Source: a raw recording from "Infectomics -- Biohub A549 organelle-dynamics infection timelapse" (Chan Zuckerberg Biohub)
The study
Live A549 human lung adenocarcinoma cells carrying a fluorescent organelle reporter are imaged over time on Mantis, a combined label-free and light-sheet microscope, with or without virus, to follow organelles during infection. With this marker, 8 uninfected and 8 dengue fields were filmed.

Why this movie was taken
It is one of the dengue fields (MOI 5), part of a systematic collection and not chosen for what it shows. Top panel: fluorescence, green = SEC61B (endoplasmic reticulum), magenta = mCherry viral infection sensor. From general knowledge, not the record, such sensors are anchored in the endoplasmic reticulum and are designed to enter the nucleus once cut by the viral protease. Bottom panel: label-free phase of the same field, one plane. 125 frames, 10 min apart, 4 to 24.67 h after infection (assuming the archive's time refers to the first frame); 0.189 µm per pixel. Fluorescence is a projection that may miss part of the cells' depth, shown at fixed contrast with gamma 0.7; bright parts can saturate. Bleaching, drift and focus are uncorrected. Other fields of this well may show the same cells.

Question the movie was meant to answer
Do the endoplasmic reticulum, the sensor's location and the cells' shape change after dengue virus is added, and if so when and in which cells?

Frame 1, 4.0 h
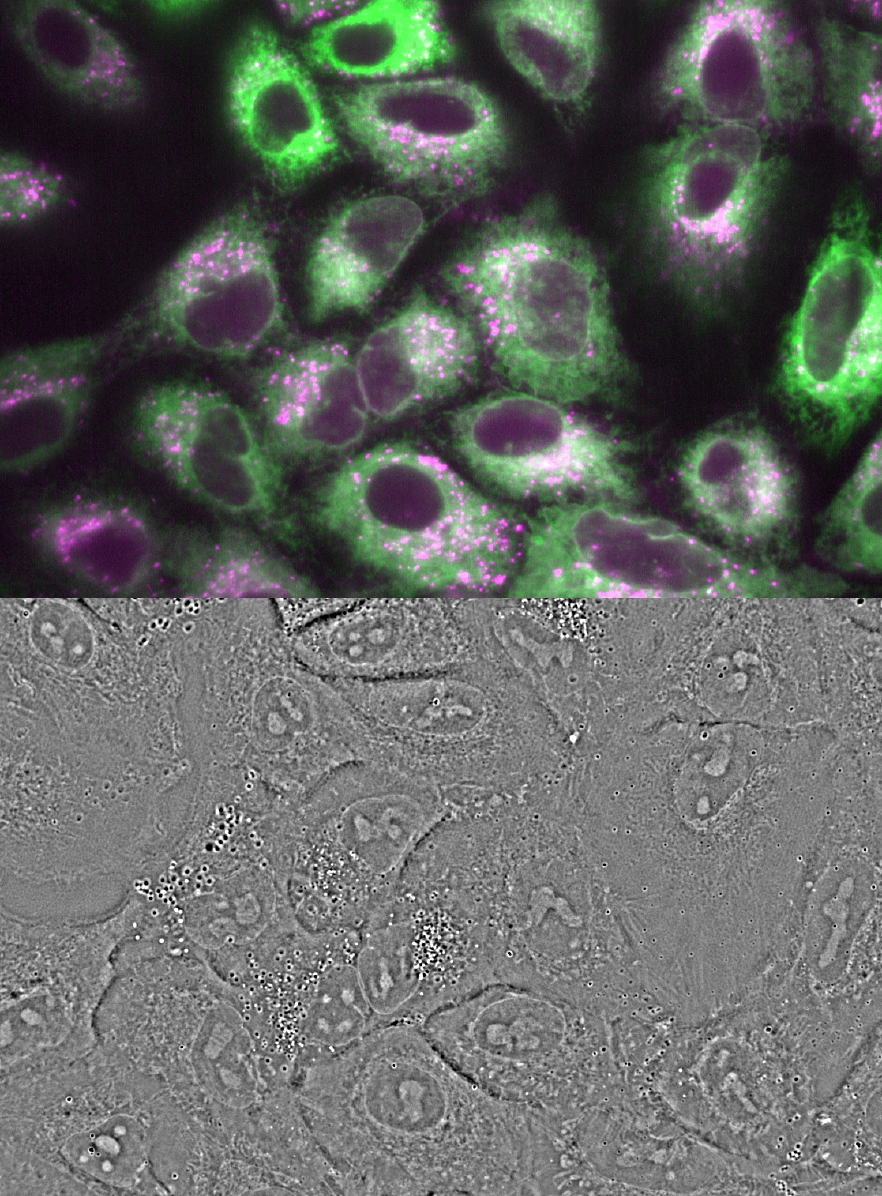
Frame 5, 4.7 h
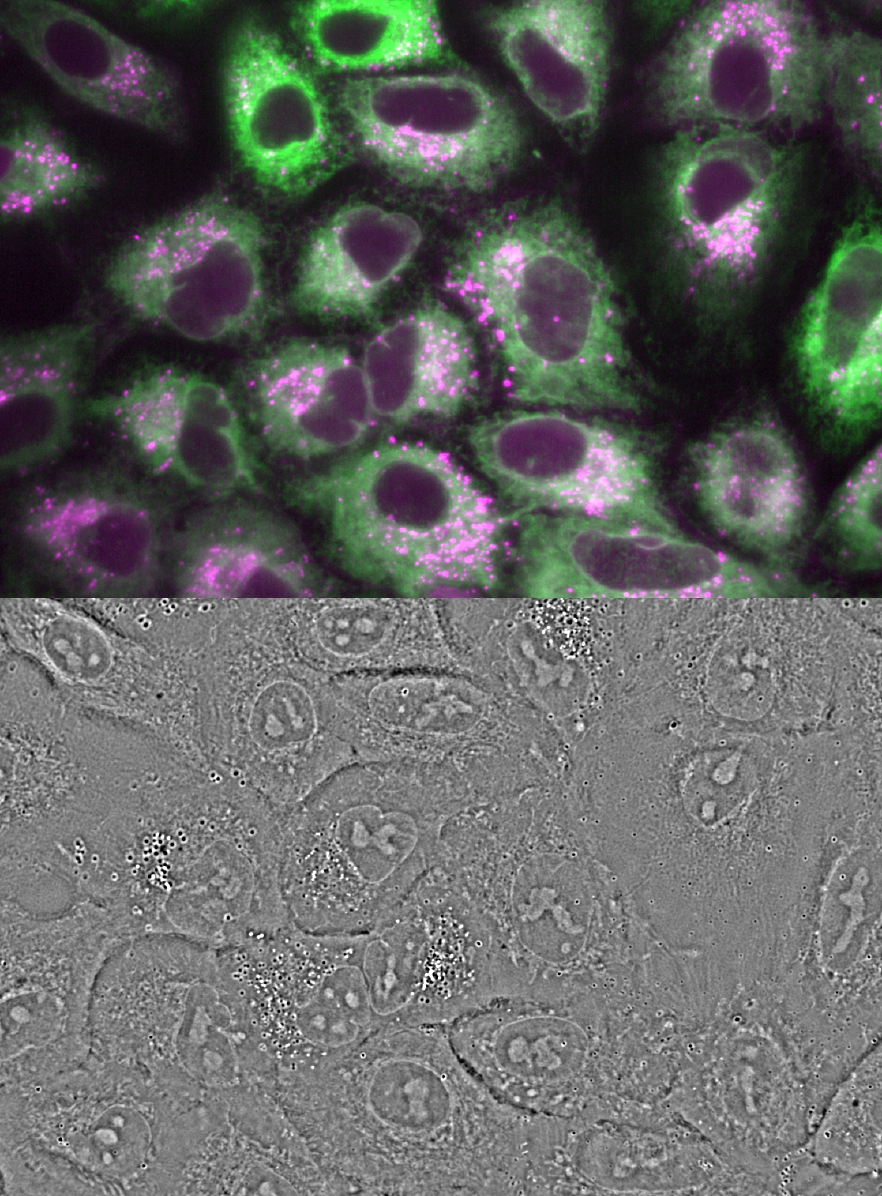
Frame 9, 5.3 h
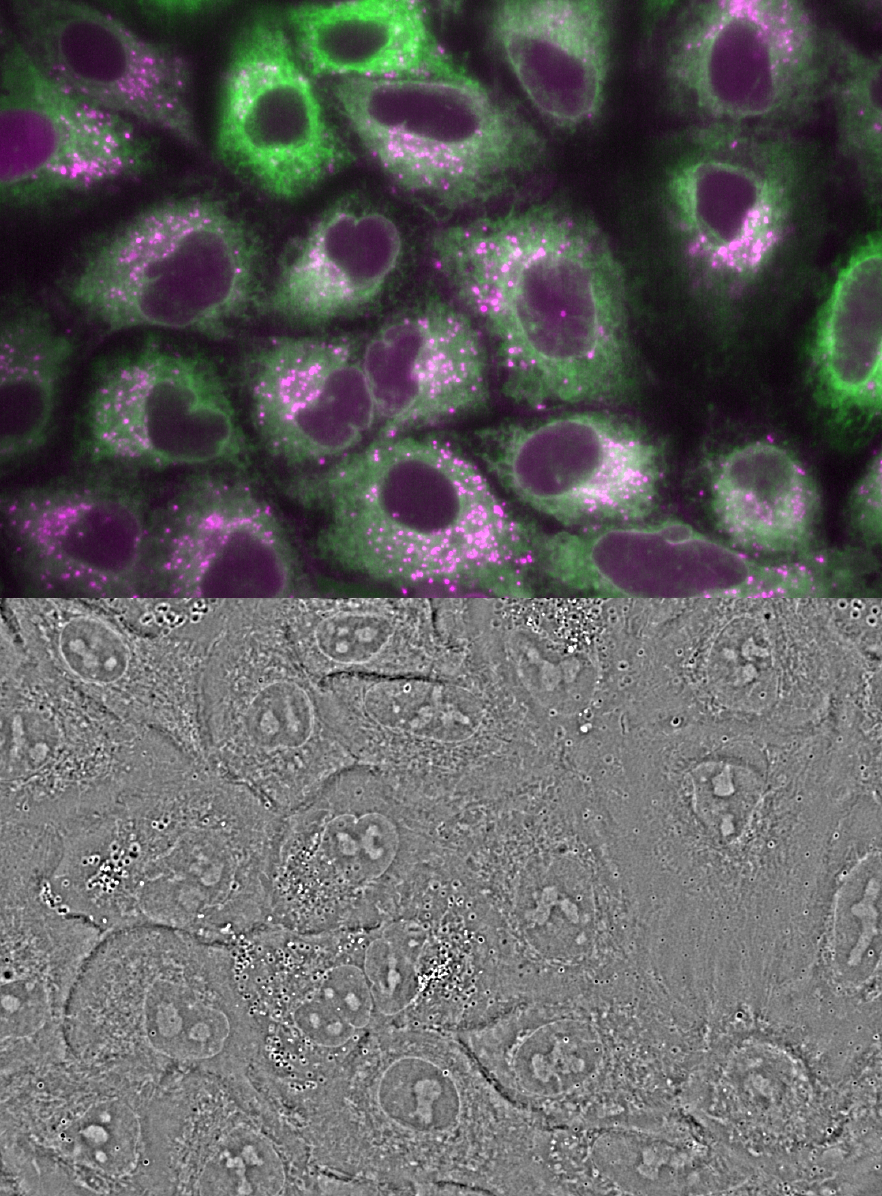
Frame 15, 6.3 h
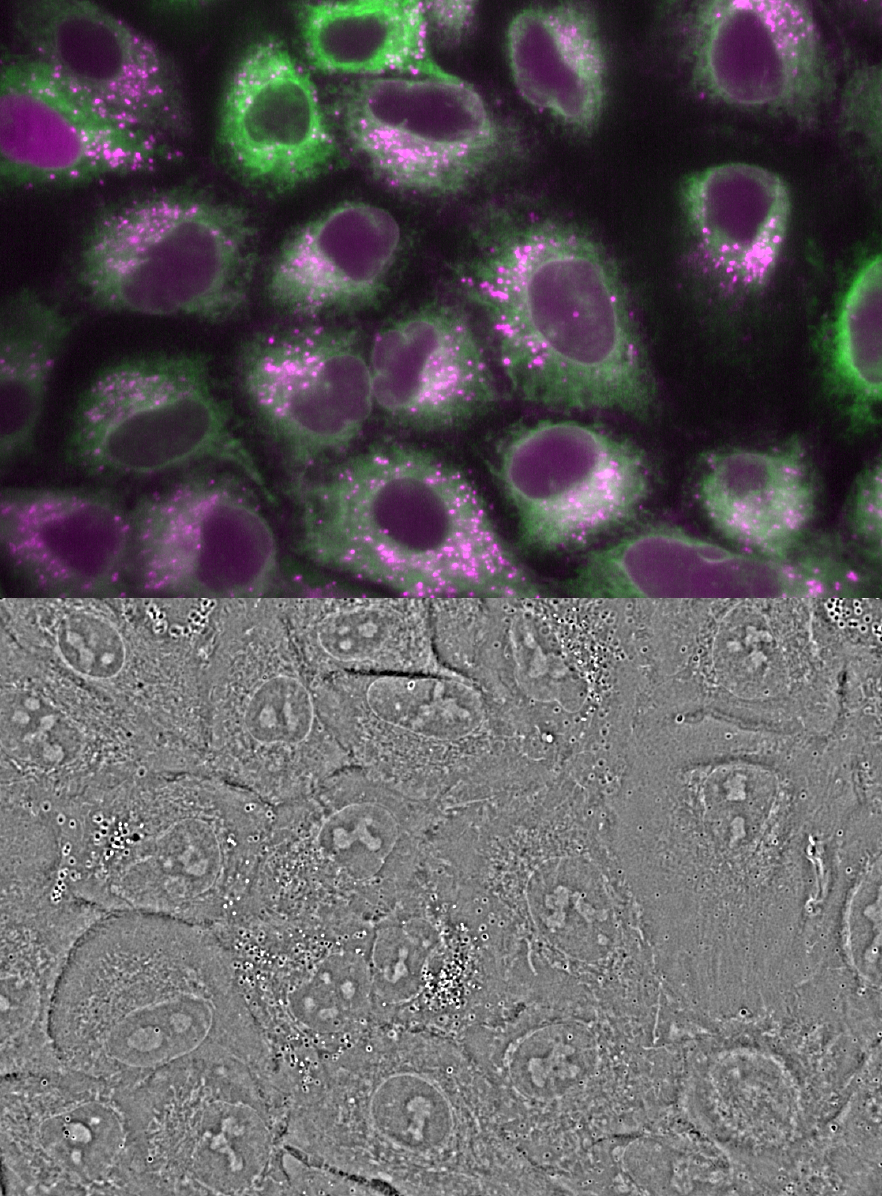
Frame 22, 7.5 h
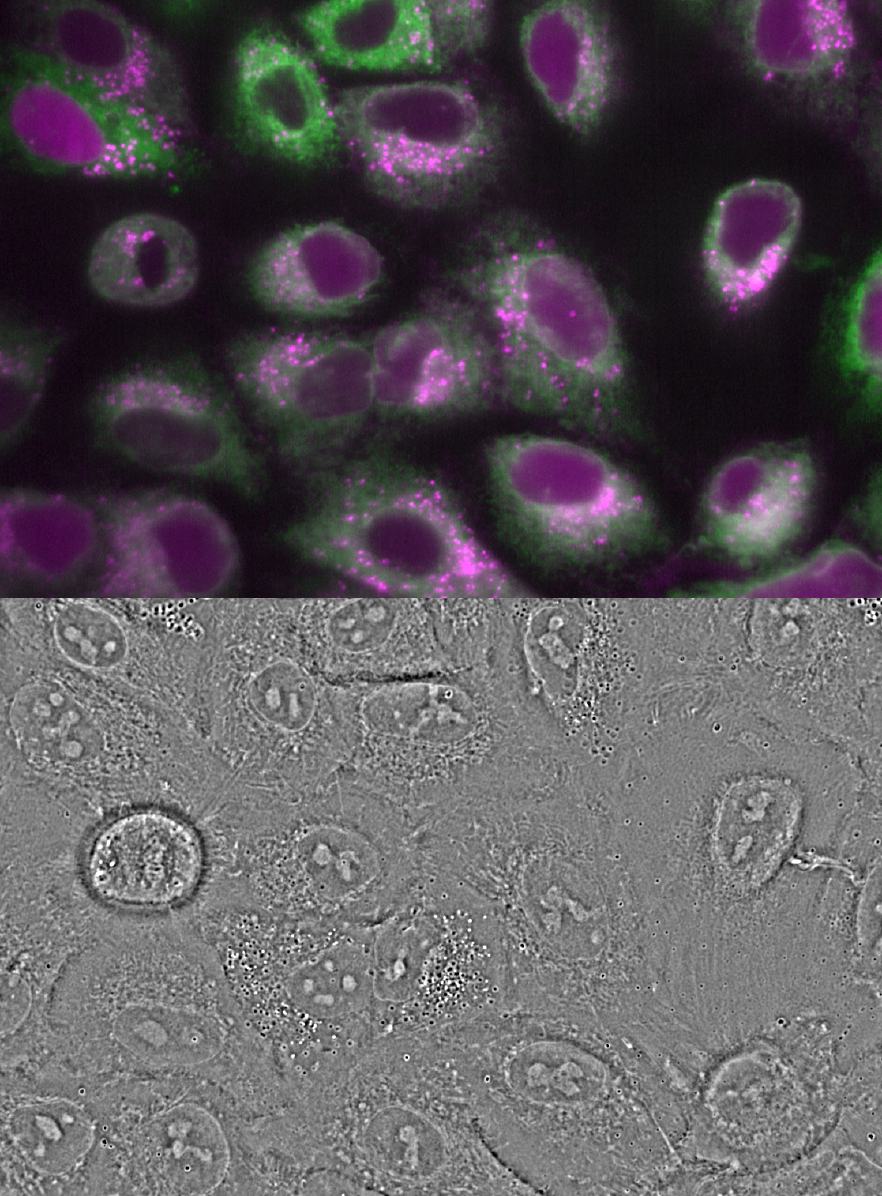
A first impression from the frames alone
Refractile granules disappear as nuclear sensor builds up. Seen: coarse, high-contrast granule clusters in these cells at 4–8 h, still present but thinner at about 9–11 h, and largely gone by about 14.5 h, while both cells or lineages gain nuclear sensor. They do not clearly return. The notes describe granule movement early but not this loss. Established: dengue is reported to drive breakdown of lipid droplets (lipophagy) to feed replication. Inference: if the granules are lipid droplets, the phase channel may be showing their consumption in single cells. Focus drift, serum starvation or dilution by division could also explain it.

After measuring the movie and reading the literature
Cell granules fade with or without dengue
Clusters of small high-contrast granules in these lung cells fade by about 15 hours, but three of three uninfected fields filmed alongside also lost them over the same hours, so the fading is not evidence that the virus is consuming fat.

Two tests that the lipid reading needs could not be run: a lipid stain and other focal planes. The test that could be run, the uninfected control, came out against a viral cause.

The fading itself is seen. In the central pair of cells, counts of ringed dark granules are 21 to 27 until about 9 h, 5.6 at 14 h and 2.0 at about 16 h, and the granules visibly shrink and dim. The left lineage dips near 7 h only because it rounds to divide; its count returns by 9 h, and the lasting loss runs on to about 17 h. Nuclear sensor in the pair rises over the same hours.

Three of three uninfected fields lose granules too. By frames 61-70 they keep 0.51, 0.39 and 0.37 of the start; the three dengue fields keep 0.39, 0.59 and 0.28. Among granule-rich tiles chosen by one rule, 14 of 18 uninfected and 13 of 13 dengue tiles fell below half. The uninfected interphase nuclei stay free of sensor in the frames viewed, while nearly all cells of a second dengue field have it by frame 64. Anything that happens in all wells during these hours must coincide with sensor entry in an infected one.

Several measurements lean the other way. Four uninfected tiles kept half or more of their granules and no dengue tile did; one uninfected cluster lasts to the end. These tiles are not tracked cells, and the wells are few, so this is a hint at most. A looser contrast threshold weakens the loss, to 0.90 in one dengue field, and the first, loosest detector rose because fine texture grows.

Could the images alone have produced it? The phase panel is one plane, so granules moving in height can change contrast or polarity, and single-frame counts respond to focus. The finest detail falls 5-12% in five of six fields, but a blur that removes a third of the granules costs 36% of that detail; specks on bare substrate in B2 remain while granules there fall to 0.28. Height change stays open. Display scaling is fixed, and the fluorescence projection does not enter the granule counts.

Most likely, inferred and untested, is a shared culture process: cells using or clearing stored material after handling. Starvation-driven droplet breakdown in cultured cells is in print, as is dengue lipophagy, while dengue can also raise droplets in leukocytes and macrophages. The record has no paper. What remains is a control observation in six fields from three wells: these granules fade without virus, so fading cannot be read as viral lipid use here.

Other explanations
1. Dengue-driven lipophagy as the main cause, about 5%. For: reported for dengue in hepatocytes; overlap with sensor rise; 13 of 13 against 14 of 18 tiles. Against: 3 of 3 uninfected fields lose granules to a similar extent. B2 lacks the sensor, so infection there cannot be confirmed.
2. Focus drift, or granules or cells changing height, about 20% as main cause. For: one plane; polarity flips when a cell rounds; the fine 0.2-0.3 frequency band falls 5-12% in 5 of 6 fields between start and frames 61-70; an artificial blur of 0.5 px costs 31% of the count. Against: that blur also costs 36% of the same band, far more than seen; the 0.15-0.2 band rises in 5 of 6 fields; nuclear outlines stay sharp; substrate specks in B2 keep most of their contrast (-53 to -45 by frame 70, ranging -39 to -61), while its granules fall to 0.28. The deciding test, other focal planes, cannot be run here.
3. Dilution by division, under 5%. The central pair does not divide in the frames viewed to frame 70; the left lineage regains its count after division.
4. Detector artefact, under 5%. The first loose detector rose with fine texture; the strict one agrees with the eye.

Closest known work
PMC3185800 (opened, passages): nearest for the proposed cause. Reviews dengue-induced, autophagy-dependent loss of lipid droplet volume and triglyceride. Same virus and direction; differs because our granules are unidentified and uninfected cells lose them too.
PMC11721518 (opened, passages): nearest for the preferred cause. Starvation drives lipid droplet breakdown in cultured U2OS cells without virus. Same direction; differs in imposed starvation, oleate loading and lipid stain.
PMC11051834 (opened, passages): flavivirus lipid droplet review; also cites droplet increase in dengue-infected leukocytes and macrophages.
PMC11166935 (opened, passages): label-free imaging of droplets in SARS-CoV-2-infected U2OS cells with uninfected controls; droplets increase.
PMC6922317 (opened, passages): label-free refractive-index imaging recognises lipid droplets, checked with Bodipy; shows gain after oleate, no infection.
Left as new: only a control observation that these unidentified A549 granules fade in infected and uninfected wells alike.

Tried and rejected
Loose spot counts rose over time because fine cytoplasmic texture grows in most fields; rejected as a measure of coarse granules, and reported because they went the other way. Hand-picked windows replaced by rule-chosen tiles. Pure blur judged insufficient, not excluded with height change. Division rejected. A dengue-versus-control difference was looked for and not established. Not possible here: other planes, lipid stain, inhibitors. Not done: alignment to sensor onset cell by cell, since uninfected cells without sensor entry already lose granules.

